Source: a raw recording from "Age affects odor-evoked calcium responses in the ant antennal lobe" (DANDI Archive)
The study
The authors image calcium in the antennal lobe of living clonal raider ants (Ooceraea biroi), given general odorants, alarm pheromones or paraffin oil solvent, to ask whether odour coding differs between about two-week-old, nurse-like ants and about two-month-old, forager-like ants.

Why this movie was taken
It is one recording of many, not chosen for what it shows. A 61-day-old worker gets 3% ethanol, a general odorant, triggered from 2.4 to 7.4 s. GCaMP6s in Orco-positive olfactory sensory neurons reports calcium in their axons in the glomeruli. Two-photon, right antennal lobe; up is lateral, right anterior, though the picture may be rotated or mirrored. Top row: mean of 4 planes 25-70 µm deep; bottom: mean of 4 planes 85-130 µm deep. Left: fluorescence. Right: change from the mean of the first 3 volumes (dark grey none, brighter a rise, black a fall). 40 volumes, 1.21 s apart, 0 to 47.18 s; 0.385 µm per pixel. Only 8 of 33 planes are used, so other glomeruli are missed. Planes are aligned in x and y only: depth shifts can cause flicker or lobe-wide bright and dark mottling, and bleaching slow dimming. Contrast differs between rows.

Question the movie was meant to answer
Does calcium in the imaged glomeruli change around the ethanol stimulus in this older ant, and if so where and when?

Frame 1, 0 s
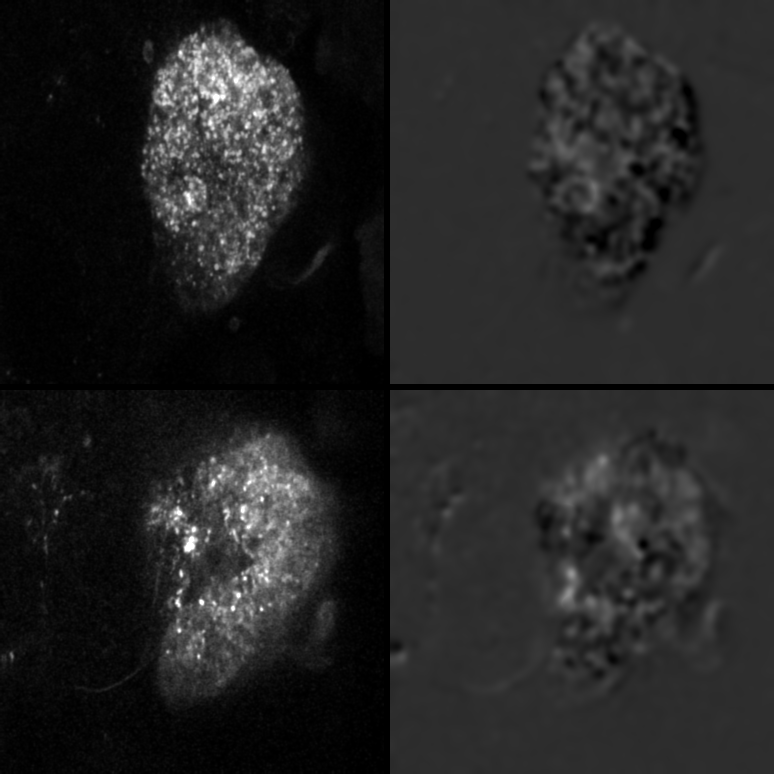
The axons of the ant's olfactory sensory neurons are at rest, about two seconds before ethanol arrives. Each neuron sits in the antenna, where its odorant receptor works with the co-receptor Orco as an ion channel. In ants generally, neurons sharing a receptor converge on one glomerulus, several hundred in this species, where they synapse onto projection and local neurons. An odour that opens the channels drives spikes, and calcium entering the axon terminals triggers transmitter release. GCaMP6s reports that presynaptic calcium, so the test is which glomeruli, if any, ethanol recruits in this forager-aged worker.

Resting fluorescence already fills the lobe. The superficial planes show densely packed, speckled neuropil, probably clustered axon branches and terminals, with one small rounded patch standing out, perhaps a single glomerulus. Deeper, labelled neuropil surrounds a dim core edged by bright puncta, plausibly a region with few sensory terminals. Brightness reflects reporter amount as well as calcium, so it does not show which glomeruli are active.

The change map is finely mottled, with rises beside falls and a dark fringe along one superficial edge. Because this volume belongs to its own baseline, slight tissue movement or noise explains that better than odour-evoked activity.

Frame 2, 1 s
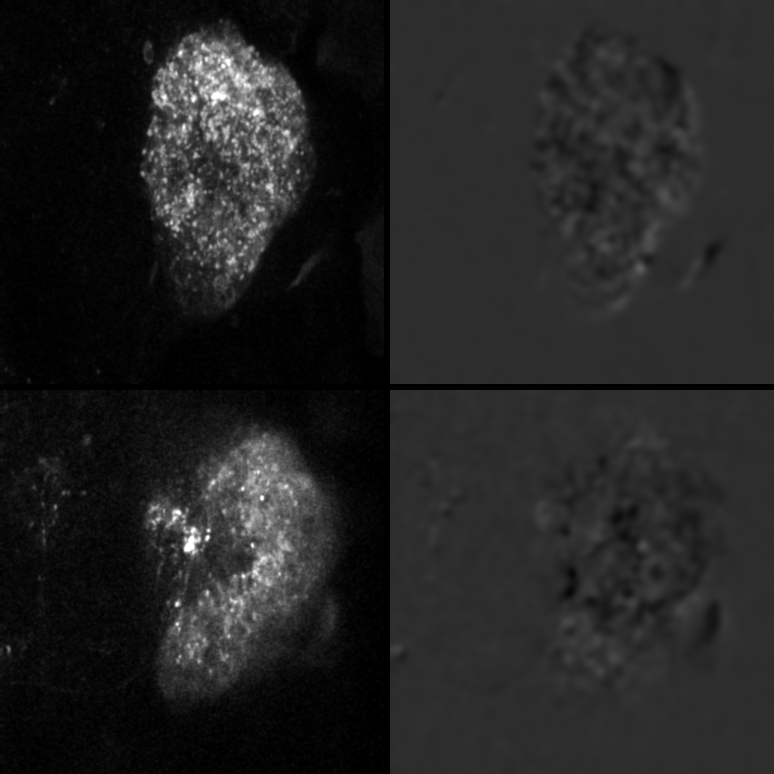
The sensory axons show no sign of a calcium response yet, and ethanol is still about a second away. What changed is probably the position of the brain: the tissue seems to have shifted in depth, bringing slightly different neuropil into the imaged planes. The small rounded patch in the superficial planes loses its outline, leaving only some of its bright puncta, many puncta around the deep core have disappeared, and the deep neuropil now opens on one side beside a bright cluster. The thin streak outside the lobe has changed as well, which calcium in glomeruli would not explain. In a living ant, muscle contractions or haemolymph pressure could move the brain this way, though neither is visible here.

The bright cluster persists, with fine strands running from it, possibly bundled sensory axons. Across the gap, outside the lobe, a sparse branched process with beads is faintly visible at rest, as it was at 0 s. The change map is mixed, its deep bright patches replaced by weak rises and falls. This sets a caution for ethanol: a real response should fill a glomerulus-sized region and last across several volumes.

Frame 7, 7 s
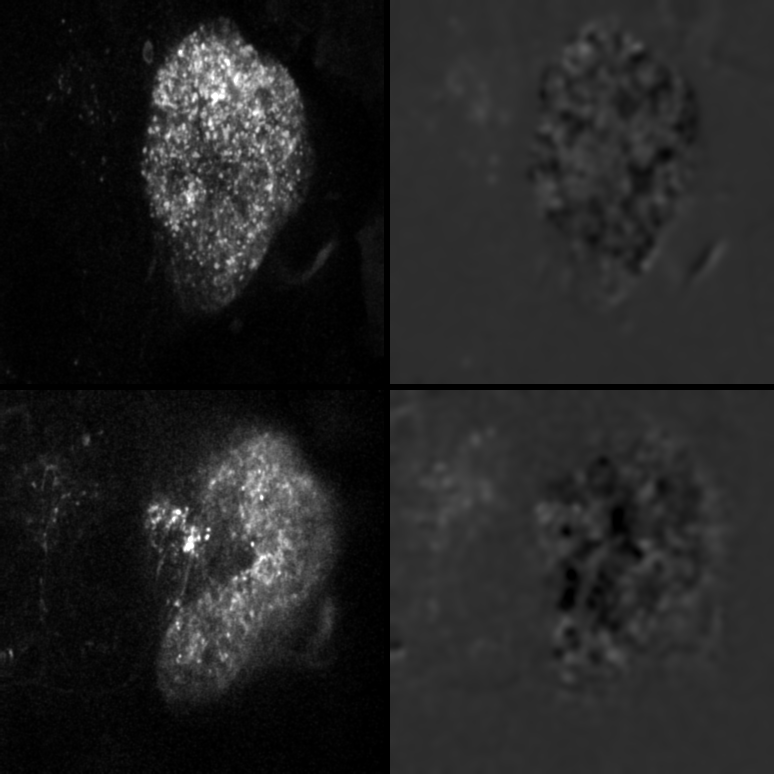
Labelled processes outside the antennal lobe, across the gap from the deep bright cluster, probably take up calcium in response to the stimulus. They show no rise at 2 s, when ethanol is triggered, stand about 40% above their pre-odour level at 4 s, peak near 75% at 5 s and are still almost 50% up at 7 s. The rise covers a branched arbor, its thin stalk and a diffuse haze, and from 5 s it also appears on the same side in the superficial planes. The arbor was already in view before ethanol, and the lobe keeps nearly the same appearance as at 1-2 s, so a depth shift alone would hardly brighten both depth ranges at once. Slight movement still changes the fine fibres and the streak outside the lobe. A similar rise begins in the same volume in a second ethanol recording from this ant, although there the brain also moves. The neurites' identity is unknown, and an airflow or solvent response cannot be excluded.

Within the lobe, no glomerulus-sized region of sensory terminals shows a convincing sustained rise. A curved brightening beside the deep core at 6 s has largely gone by 7 s, and such changes are no larger than those seen without odour. By contrast, 3-hexanone roughly doubles the signal of one compact patch in this same ant, so most imaged glomeruli appear not to respond strongly to ethanol, though weak responses could be hidden.

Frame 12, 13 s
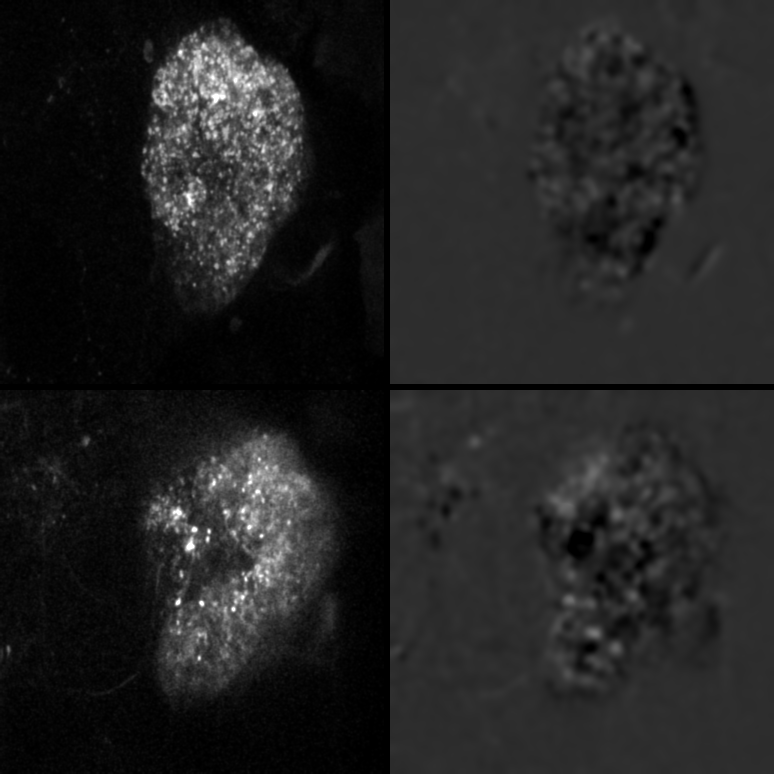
The response outside the lobe subsides while the glomerular axons still show no convincing ethanol-evoked rise, either late in the stimulus or in the roughly six seconds after it ends at 7.4 s. The outside processes are about a third above their pre-odour level at 8 s, about 10% above it at 12 s and back to it by 13 s. This smooth decline runs through 12 s without any large rearrangement of the lobe, as expected if calcium is being cleared and GCaMP6s relaxes. It began before the odour ended, which could reflect adaptation. Dark spots among the processes from 10 s suggest that slight displacement also contributes.

In the superficial neuropil, rises and falls swap places from volume to volume, and none fills and holds a glomerulus-sized region.

At 13 s the deep tissue probably shifts abruptly in depth. The bright cluster dims, separate puncta ring the core, labelled neuropil closes the gap beside it, and a different thin fibre appears outside the lobe. This resembles the arrangement at 0 s, as if the brain had moved back towards its starting depth. The new bright patch beside the core is therefore more likely neuropil entering the planes than a delayed glomerular response.

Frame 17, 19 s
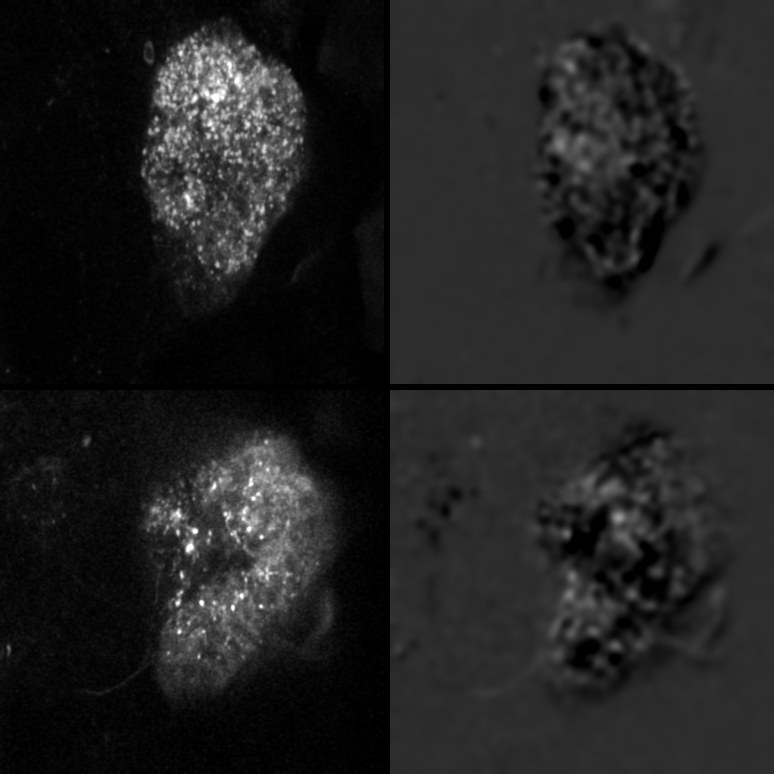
The sensory axons remain without a convincing glomerular response about twelve seconds after ethanol ends, while the brain probably keeps moving slightly in depth. A deep patch beside the core, brightest at 16 s, disappears at 17 s and returns changed by 19 s. A neighbouring, roughly glomerulus-sized patch also comes and goes. In the superficial neuropil, a broad rise at 15 s weakens and then reappears at 19 s, with dark edges and stronger mottling. Tissue outside the lobe changes in the same volumes, which favours movement over odour-driven calcium.

The fall beside the deep bright cluster is steadier, as is the weaker fall in the sparse outside processes. Reduced calcium, perhaps through presynaptic inhibition, cannot be excluded, but the deep fall was already present at the abrupt shift at 13 s. More likely, labelled structures in the baseline have left the planes: the baseline mixed different depths, so even a partial return could leave lasting falls.

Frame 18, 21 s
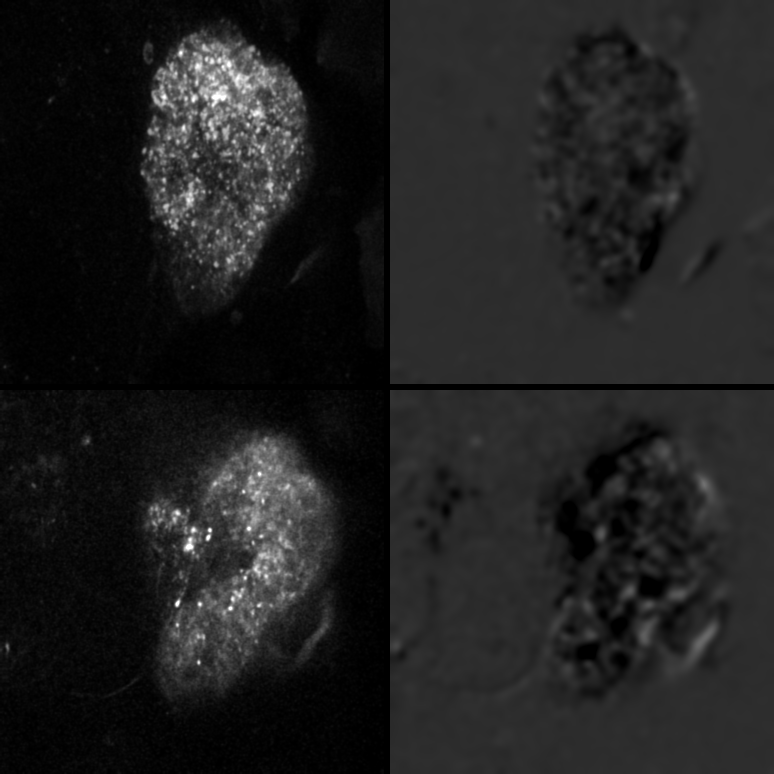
The brain has probably shifted in depth again within about one volume, so this change does not look like activity in the sensory axons. The deep neuropil draws apart from the bright cluster, many puncta around the core disappear, and the core opens on that side, much as it did at 1 s. The streak outside the lobe also sharpens, which glomerular calcium would not explain.

The bright patches beside the core at 19 s vanish along with the neuropil that filled this gap, while deep falls now line the newly opened edge. This supports the view that those patches were labelled terminals entering the planes rather than a late ethanol response. The broad superficial rise also fades, leaving weak mottling.

The small falls in the sparse outside processes persist through the shift. Reduced calcium, bleaching or displacement from their baseline depth could each contribute, and these frames cannot separate them. No glomerulus shows a convincing response.

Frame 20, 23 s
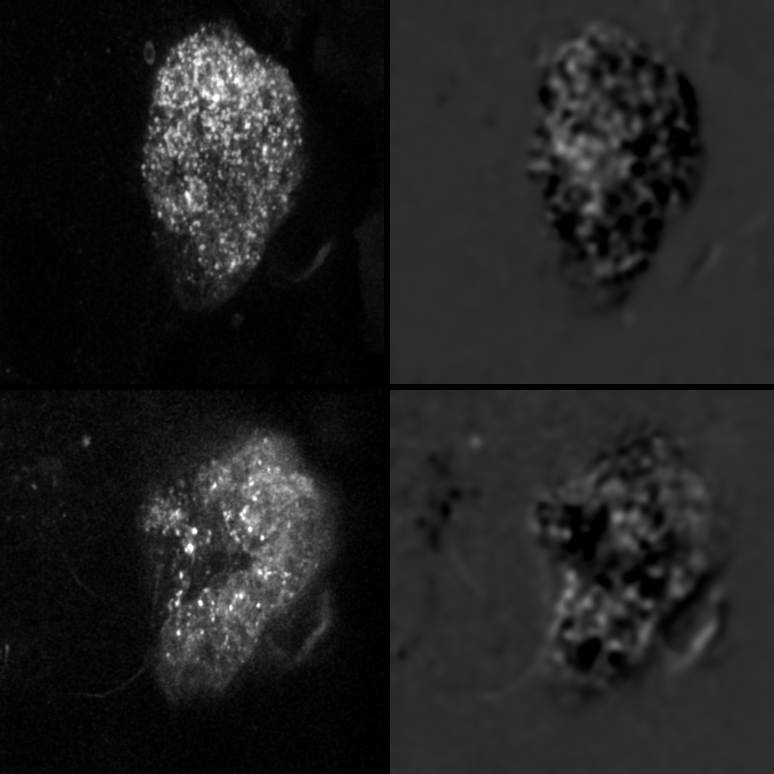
The brain has probably moved in depth once more, partly back towards its arrangement at 0 and 13 s, and the sensory axons still show no convincing response about 16 s after ethanol ends. At 22 s the tissue lies close to its baseline position, and the rises and falls weaken across much of the lobe. By 23 s puncta reappear around the deep core, a different thin fibre shows outside the lobe, and the small rounded superficial patch, perhaps one glomerulus, becomes distinct again. Strong mottling returns in both depth ranges within that single volume.

The broad superficial rise also returns, but beside many falls and a dark edge. Its recurrence with these rearrangements suggests different axon terminals entering the planes, not repeated firing.

The falls in the sparse outside processes barely change as the lobe rearranges. This makes the latest shift an unlikely cause, but leaves bleaching, lower calcium or a lasting displacement possible.

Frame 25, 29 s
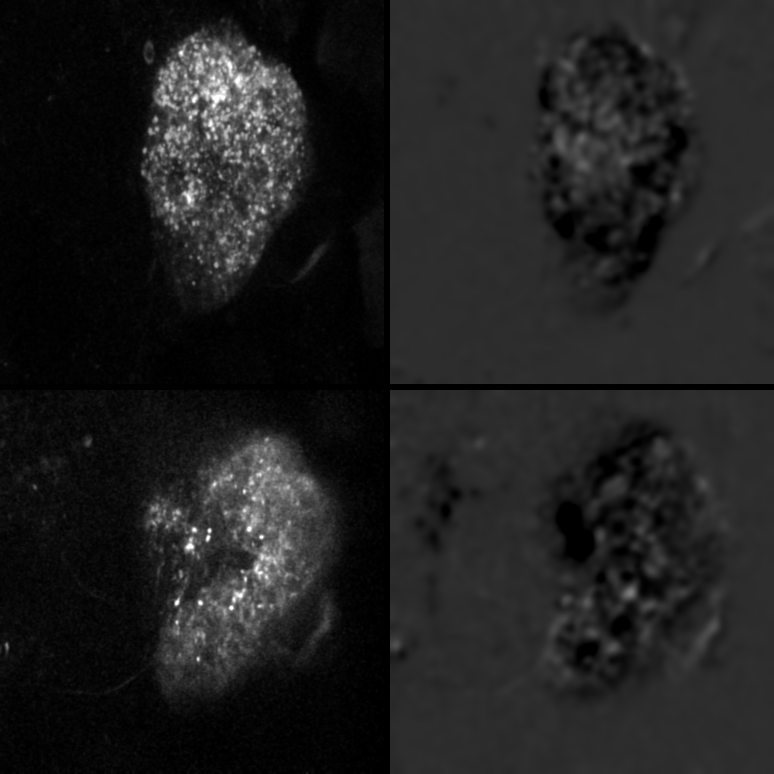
The deep neuropil probably settles back through smaller depth shifts, while the sensory axons still show no convincing response some 22 s after ethanol ends. Scattered rises across the deep lobe peak at 24 s, drop at 25 s, partly recover at 27 s and are weak by 29 s. The streak outside the lobe brightens and fades in step with them, so movement explains this better than repeated firing. Fewer distinct puncta now ring the core, and the superficial rise is weaker, though it lingers centrally beside dark patches.

The fall beside the deep bright cluster behaves differently: it contracts from a ragged area into a compact, roughly glomerulus-sized patch that stays dark while its surroundings fluctuate. Lower calcium in one group of terminals remains possible, but the patch lies in the gap between the cluster and the main neuropil, so displaced baseline structures are likelier. The outside falls hardly change, consistent with bleaching or lasting displacement.

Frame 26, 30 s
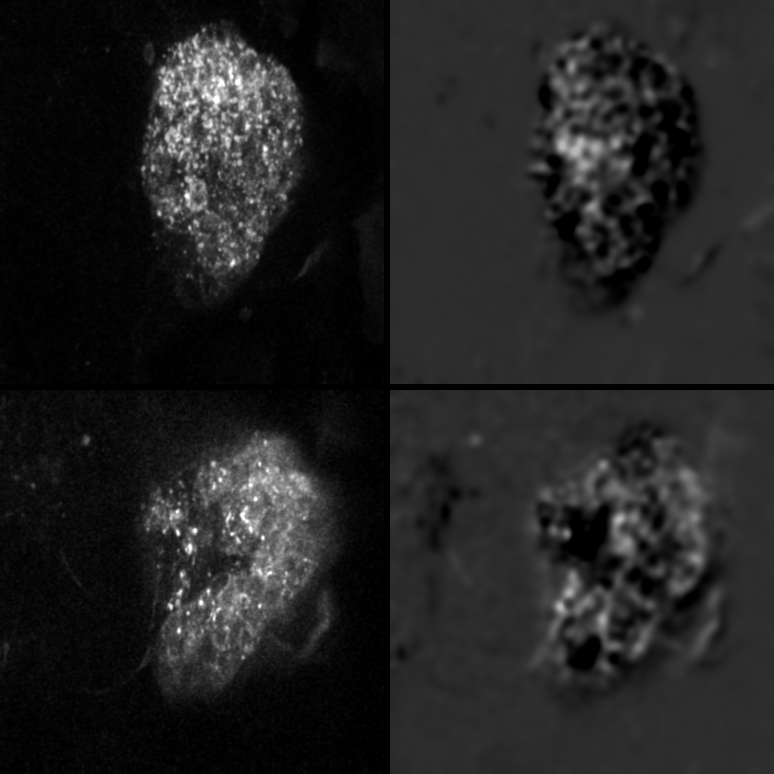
The brain has probably shifted abruptly in depth again, 23 s after ethanol ends, so this lobe-wide change does not look like renewed firing of the sensory axons. Within one volume, the deep neuropil opens towards the bright cluster, as it did at 1 and 21 s. A curl of puncta appears beside the core, and finer strands show in the rest of the deep lobe. The streak and thin fibre outside the lobe change shape too, and the superficial neuropil thins at one end.

Rises spread through the deep lobe among dark patches, while the central superficial rise strengthens as falls deepen around it. That rise keeps recurring in one place, so a local calcium change cannot be fully excluded.

The compact fall beside the cluster is less independent of movement than I suggested at 29 s: it now extends towards the core, and bright spots appear along its cluster side. The outside falls hardly change.

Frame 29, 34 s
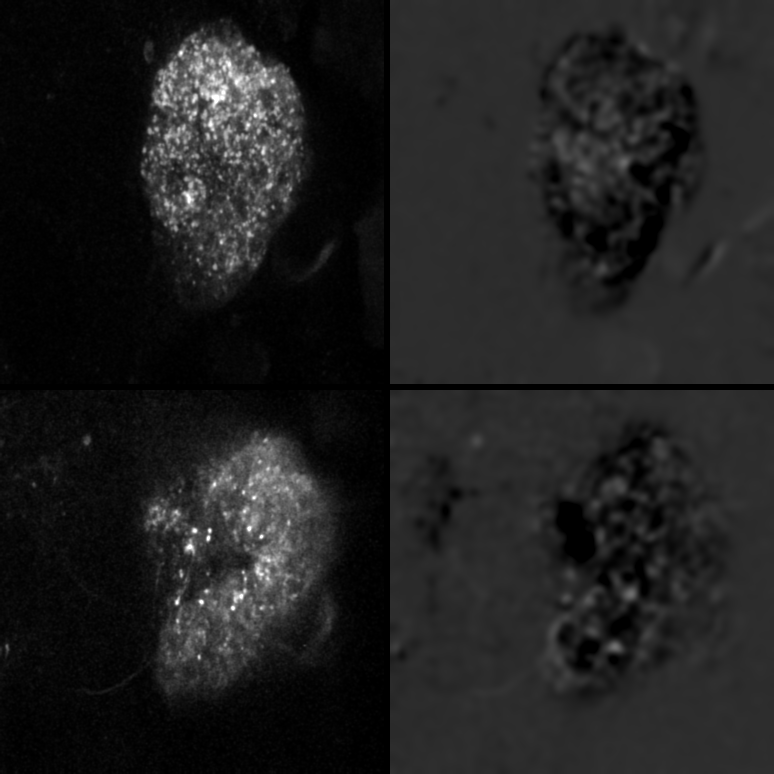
The brain probably holds its displaced position for about three volumes, then shifts in depth again between 33 and 34 s, while the sensory axons give no convincing response some 27 s after ethanol ends. Rises along the outer rim of the deep lobe strengthen at 31 s, persist at 33 s and collapse together by 34 s. The streak outside the lobe rises and falls with them, and a dark band lies between it and the rim, as expected if edges moved rather than terminals fired. Because these rises lasted several volumes, persistence is a weaker test of a real response than I proposed at 1 s.

At 34 s the deep cluster again stands apart from the main neuropil, and the fall between them shrinks back to the compact patch seen at 29 s. Another compact fall, at the far end of the deep lobe, breaks up in the same volume. Both changes support displacement over inhibition. The central superficial rise fades to a faint haze, while the sparse outside falls persist, still consistent with bleaching or lasting displacement.

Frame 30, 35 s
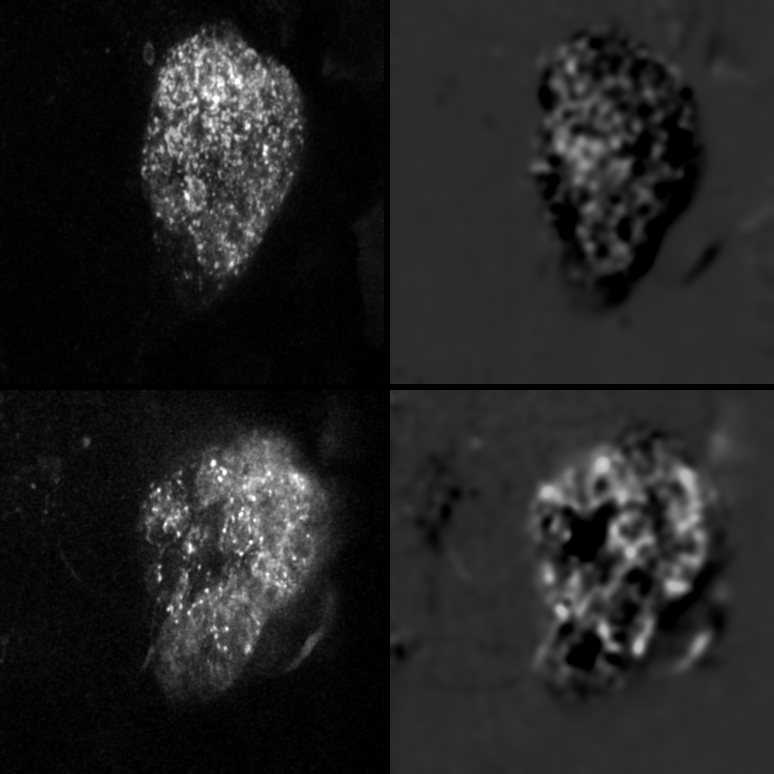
The brain has probably shifted sharply in depth again, about 28 s after ethanol ends, which explains the lobe-wide change better than a late burst of sensory firing. The streak outside the lobe gives a clue to direction: it fades from the superficial planes while brightening at the matching place in the deep ones. If it is one structure, the tissue has moved deeper, so each set of planes now samples shallower anatomy. The superficial neuropil tapering at one end and the deep neuropil becoming more punctate both fit this.

Within that single volume, rises appear along the deep rim, around the cluster and in a ring about glomerulus size beside the core. A dark band again separates rim from streak, and the compact fall spreads towards the core as at 30 s. The central superficial rise also returns, further tying it to movement. The sparse outside falls persist, and no glomerulus shows a convincing ethanol response.

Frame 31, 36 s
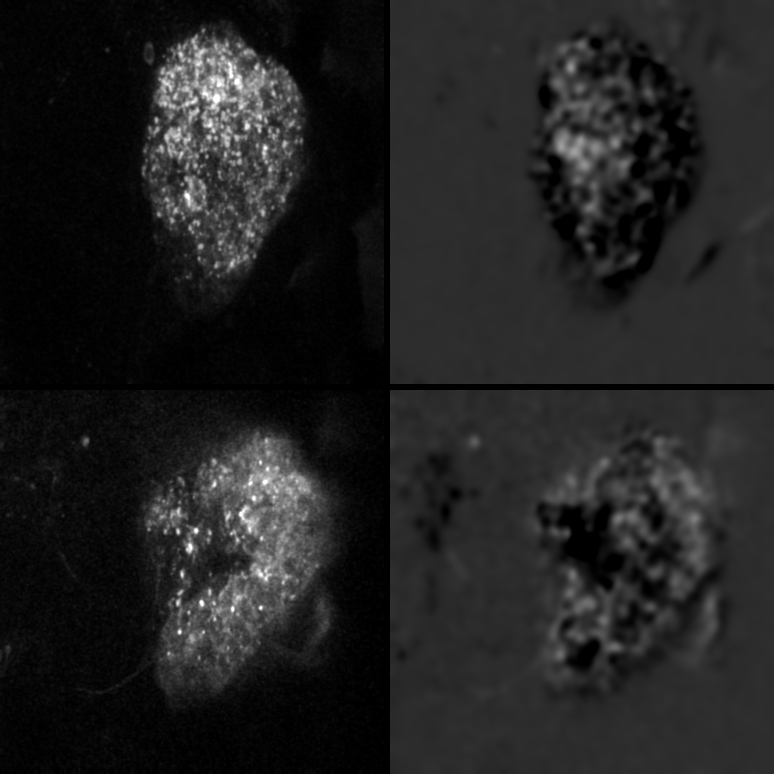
The deep tissue has probably moved back in depth within one volume, about 29 s after ethanol ends, so the sensory axons still show no convincing response. The deep neuropil opens towards the bright cluster, as at 1, 21 and 30 s, and many puncta around the core disappear. The streak outside the lobe dims into a broader curve in the deep planes while a very faint trace returns superficially, a partial reverse of 35 s. A different thin fibre also appears beyond the lobe's far end.

The glomerulus-sized ring beside the core breaks up and the rim rises weaken together, as expected if 35 s sampled displaced terminals rather than active ones. The fall beside the cluster now spreads into the cluster itself and towards the core.

The superficial neuropil, by contrast, looks almost the same as at 35 s. The planes are scanned one after another, so the tissue may have moved only while the deeper ones were being sampled. The central superficial rise persists, strengthening slightly on one side, but with its surroundings hardly shifted this says little about whether it is calcium. The outside falls persist.

